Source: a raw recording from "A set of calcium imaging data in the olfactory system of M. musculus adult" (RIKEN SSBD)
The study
In vivo two-photon GCaMP imaging of the adult mouse olfactory system (sensory neurons, their axon terminals, mitral/tufted cells), comparing activity during nasal airflow and during odors at several dilutions.

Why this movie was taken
It is one recording of many, in a series with different odor mixtures and periodic or continuous airflow. It shows the olfactory bulb; the signal is inferred to come from mitral/tufted cell dendrites in glomeruli. GCaMP (variant not recorded) brightens when calcium rises. Odor, from the file label: amyl acetate + valeraldehyde 1:100000, proportions unknown. Airflow is inferred to be periodic, one artificial sniff per 0.6 s. Stimulus times are not recorded; onset of the first of six presentations is inferred at about 48 s. Both panels show the same 509 x 24 µm strip, 0.66 µm per pixel. Top: fluorescence in gray, lightly smoothed. Bottom: dF/F against the 41-46 s mean, 4 µm blur: black no change, red +30%, yellow +80%, white +150% or more, blue -25%, cyan -50%. 188 frames, 0.106 s apart, each the mean of 3 scans, cover 41.0-60.8 s of a 315 s recording. No motion or bleaching correction.

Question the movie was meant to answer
Does calcium in this strip change with airflow or around the inferred odor onset, and if so where and when?

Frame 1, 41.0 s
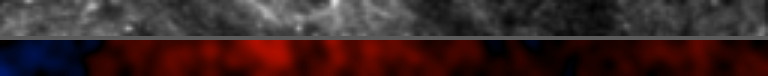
The strip crosses the olfactory bulb of a living mouse, where the GCaMP signal probably comes from mitral and tufted cell dendrites in glomeruli. Each glomerulus collects axons from sensory neurons that share one odorant receptor. Those axons release glutamate onto the dendritic tufts, directly and through external tufted cells, and calcium enters through NMDA receptors and voltage-gated channels. Periglomerular and short-axon cells restrain both sides, so a glomerulus can be excited or suppressed. In other work, olfactory sensory neurons also respond to the mechanical push of air, so airflow alone can drive the bulb. The experiment asks how that airflow activity changes when a dilute ester and aldehyde mixture arrives, inferred at about 48 s.

Before that time, the neuropil is already unevenly active: calcium across most of the strip sits modestly above its own 41–46 s mean, by 5–10% in most places and up to about 20% beside the brightest neuropil, while roughly the first 50 µm sits slightly below it. Different glomeruli at different phases of the airflow cycle could produce this split, as could spontaneous activity or a slow drift. A single frame cannot separate these; a repeat every 0.6 s would favour airflow.

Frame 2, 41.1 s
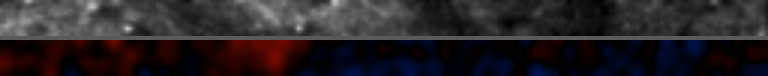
Most of the strip loses its elevated signal within about 0.1 s, and the dendritic neuropil from the brightest region to the far end settles at or slightly below its 41–46 s mean. The first 50 µm, which was below its mean, rises slightly above it. A patch roughly 40 µm wide, about 150–190 µm along, stays up by about 10%, having fallen less than its neighbours, so the change is not a uniform dimming. The speed argues against the slow drift I suggested earlier as the cause of the split.

Glomeruli leaving the active phase of an airflow cycle at different times could give this pattern, as glutamate release stops and pumps and exchangers clear calcium. GCaMP usually decays over a few tenths of a second, so such an abrupt fall may also include some brain movement through the focal plane, which could produce opposite changes too. One drop cannot establish an airflow rhythm, and it precedes the inferred odor onset by about 7 s.

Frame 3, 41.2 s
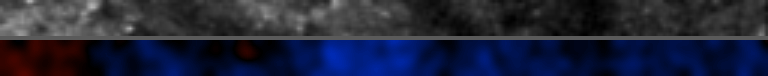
The dendritic neuropil keeps losing signal, and most of the strip is now below its 41–46 s mean. The deepest fall, to about 13% below on average and somewhat more in places, spans about 60 µm of neuropil just beyond the patch that had stayed high. That patch has now also dropped, leaving only a small spot above its mean. The first 55 µm or so remains modestly raised, so this end still behaves differently.

The staggered fall would suit glomeruli leaving an airflow-driven active phase one after another, with calcium being cleared as glutamate input wanes. Being below the mean need not indicate inhibition, because that mean probably includes active phases; periglomerular inhibition could still deepen the trough. Small bright structures stay within a small fraction of a micrometre of their places, so sideways slip is unlikely to dim such a broad area, but movement in depth could. Recovery within the next few tenths of a second would favour a rhythm, though breathing or pulse movement could also repeat.

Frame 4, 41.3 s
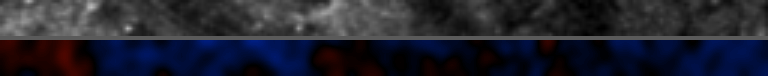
The dendritic neuropil that had fallen furthest is the first to recover. About 0.1 s after averaging some 13% below its mean, its near side is slightly above that mean and the rest is close to it. Beyond it, the signal also returns toward the mean in scattered spots, although the last 50 µm or so stays low. Between about 60 and 200 µm the neuropil remains below its mean, and the small spot that had stayed raised there has gone. The first 60 µm is still modestly up, with an abrupt edge that could be a glomerular border.

A new volley of glutamate onto the tufts could lift GCaMP this quickly, so neighbouring glomeruli may be at different points of the airflow cycle. So brief a dip is near the limit of what GCaMP can follow, and it also fits tissue moving through the focal plane and back. This partial recovery allows a rhythm, but less than one 0.6 s cycle has passed.

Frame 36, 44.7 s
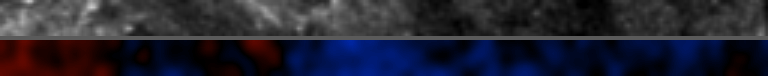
The mitral and tufted cell tufts are being driven in time with the airflow, still before the inferred odor onset. Over these 3.4 s the signal swings every 0.6 s, the inferred artificial sniff interval, around an unchanged baseline. The neuropil about 205–270 µm along swings most, by about 15% either side of its 41–46 s mean, and most of the strip by 6–7%. In the latest swing this neuropil falls from about 15% above its mean to 10% below within 0.3 s. The neuropil at 70–195 µm follows it by about 0.08 s, while the first 60 µm runs roughly half a cycle out of step, as at 41 s.

The same site under continuous airflow shows no such rhythm, so pulsed air drives it, not a heartbeat or breathing that would continue either way. Sensory axons in other mice also lock to the sniff rhythm (PMC7378796), so the lags and the opposed end may be glomeruli preferring different phases. Some tufted cells are even suppressed by inhaling clean air (PMC6597857). An oblique process about 170 µm along stands out more as the bright neuropil dims, so air pulses may also shift the tissue in depth; sideways it barely moves.

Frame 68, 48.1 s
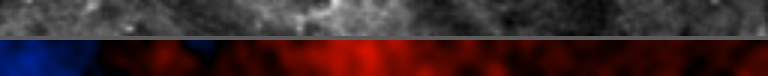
The dendritic tufts show no clear odor response yet, although the inferred onset has just arrived; they are still following the airflow. The neuropil about 190–270 µm along is up by around 20%, but it was roughly 15% below its 41–46 s mean only 0.3 s earlier, so the trough had not lifted. The first 60 µm has meanwhile gone from above its mean to below it. The opposition and the timing match the swings since 41.0 s, although this peak is slightly taller than any before it, so it is probably another cycle of the 0.6 s airflow rhythm; a branched process beside the bright neuropil brightens with it.

A first volley of odor-driven glutamate could be hidden in this peak, since GCaMP rises within about 0.1 s of strong input. But odor must first reach the epithelium and open transduction channels, which usually takes a few hundred milliseconds. A real response should keep a glomerulus raised through the next troughs.

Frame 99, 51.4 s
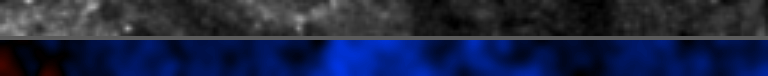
The odor mixture has strongly excited the mitral and tufted cell tufts, and the response has already ended. Calcium climbs from about 49.0 s, roughly 1 s after the inferred onset, and within 0.3 s the neuropil about 205–270 µm along reaches some 125% above its 41–46 s mean. It falls to about 35% at 49.6 s, peaks again near 115% at 49.8 s, and has rejoined the airflow swing by about 50.75 s. This is far larger than that swing and stays up through its troughs, as expected when odorant receptors drive glutamate release and calcium entry.

The far half also responds, by about 55–65%. The first 60 µm, usually opposed in the swing, now rises with the rest but about 0.15 s later, to some 43%; the 70–150 µm stretch reaches only 20–25%. These steps probably mark glomeruli with different receptor inputs. The second peak is a third smaller at the far end but nearly full elsewhere, so adaptation or presynaptic inhibition may differ between glomeruli. Under continuous airflow the same site also peaks twice about 0.6 s apart, so separate sniffs are not needed; the odor itself may be pulsed.

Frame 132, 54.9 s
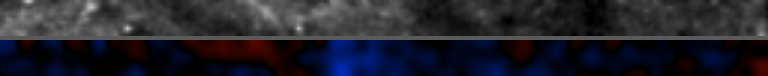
The mitral and tufted cell tufts are back in their airflow rhythm, with no odor-driven rise left. The neuropil about 205–270 µm along swings about 13% above and 15% below its 41–46 s mean in the first seconds, as before the odor. Its latest cycle is weaker at the top: it reaches about 7% above and falls to about 9% below within 0.2 s.

The order within the swing also persists: the neighbour at 70–195 µm lags by about 0.1 s and the first 60 µm moves oppositely. This is what a fixed set of glomerular phase preferences would give once the odor is gone. The first 60 µm and the far half now average about 2–5% lower than before the odor, and their upward swings are smaller. Because the baseline was flat until the response and then stepped down, steady bleaching is unlikely to explain this; reduced glutamate release, lingering periglomerular inhibition or a small focal shift could. The oblique process near 175 µm again stands out during the fall, so some airflow-locked movement in depth may be mixed in.

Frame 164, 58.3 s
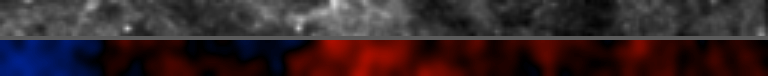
The mitral and tufted cell tufts keep following each air pulse, from a slightly lower level than before the odor. The neuropil about 210–270 µm along goes from roughly 18% below its 41–46 s mean to about 15% above it in some 0.3 s. That cycle resembles those before odor, but over these seconds its peaks are usually lower, nearer 10%, and its troughs deeper, nearer 17% below. Peaks and troughs have thus both dropped by a few percent while the size of the swing is nearly kept.

Such a downward shift could come from weak lasting inhibition, less glutamate release, bleaching or a focal drift. The same neuropil also ends 4–6% lower after odor under continuous airflow, so the fall does not depend on the air pulses. The first 65 µm again moves oppositely, and the 150–195 µm stretch is still falling as its neighbour begins to recover. The oblique process near 175 µm is sharp in the trough and blurred at the peak, so movement in depth may still add to the airflow-driven calcium.

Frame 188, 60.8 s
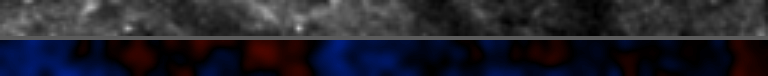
By the end of the clip, the mitral and tufted cell tufts still pulse with the airflow every 0.6 s, with no second odor response. The neuropil about 205–270 µm along makes its deepest trough of the clip, about 20% below its 41–46 s mean at 60.4 s. It then peaks only about 6% above the mean and is slightly below it again 0.2 s later. The neighbouring 165–200 µm stretch climbs from roughly 13% below to 5–10% above over those same moments, then is still slightly raised as the brighter neuropil falls. The familiar lag and the opposition at the first 60 µm therefore survive.

The average level of the bright neuropil over the last 1.8 s is about 5% below its mean, so the slow downward shift continues while the rhythm does not fade. This suits a small loss of resting signal, by bleaching, focal drift or weaker tonic glutamate release, better than a loss of airflow drive. About six frames per swing can miss its extremes, so one small peak says little. The oblique process near 175 µm is again sharp as the bright neuropil dims, so some depth movement probably remains.

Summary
In the olfactory bulb, sensory axons excite mitral and tufted cell tufts in glomeruli, and interneurons limit the response. From 41.0 to about 49.0 s the calcium signal swings every 0.6 s. The neuropil about 205–270 µm along swings by about 15% either side of its 41–46 s mean and most of the strip by 6–7%, with the first 60 µm about half a cycle out of step.

From about 49.0 s the mixture excites nearly the whole strip. The 205–270 µm neuropil reaches about +125% at 49.3 s, dips to +35%, peaks again near +115% at 49.8 s, and has rejoined the swing by about 50.75 s. The response stays up through the swing's troughs, so glutamate release and calcium entry explain it better than movement. Afterwards the airflow rhythm continues to the end, from a level a few percent lower.

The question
Yes for both. Around odor onset, calcium rises about 1 s after the inferred 48 s: most strongly at 205–270 µm, by 45–65% across the far half, and by about 43% in the first 60 µm, which lags by about 0.15 s. The 70–150 µm stretch reaches only 20–25%, and a dark band near 400 µm about 35%; these may be borders between glomeruli.

For airflow, the 0.6 s rhythm is present before and after odor, and is absent at the same site under continuous airflow, so the air pulses drive it. Calcium probably makes up much of it: the neuropil that swings most also responds most to odor, and the odor signal falls by about 70% within 0.3 s, so the indicator is fairly fast. Sideways movement is under 0.1 µm, but a process that changes contrast with each pulse means air-driven movement in depth may contribute. Stimulus times were not recorded.

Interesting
1. The two response peaks are 0.5–0.6 s apart, yet they also appear, about 0.6 s apart, under continuous airflow. Separate sniffs are therefore not required; a pulsed odor supply or a rhythm within the bulb could make them. A small bump near 50.4 s is explained by the airflow swing riding on the decaying response. Sure of the peaks, unsure of the cause; log odor at the nose and vary the pulse interval.

2. The second peak nearly equals the first at 205–270 µm but is a third smaller at the far end, with either airflow and with the companion mixture. Receptor adaptation or GABA-B inhibition of sensory terminals may differ between glomeruli. Moderately sure of the difference, unsure of the cause; image the sensory axon terminals and block GABA-B receptors.

3. After the response the first 60 µm averages up to 5–6% lower, and late peaks of the 205–270 µm neuropil fall from about 14% to 10% as its troughs deepen. The baseline was flat before odor, and the first 60 µm drops less when it responded less to the companion mixture. That suggests suppression following excitation, though focal drift or bleaching could contribute. Low confidence; compare all six presentations with odor-free trials, using a calcium-insensitive marker to correct for movement.

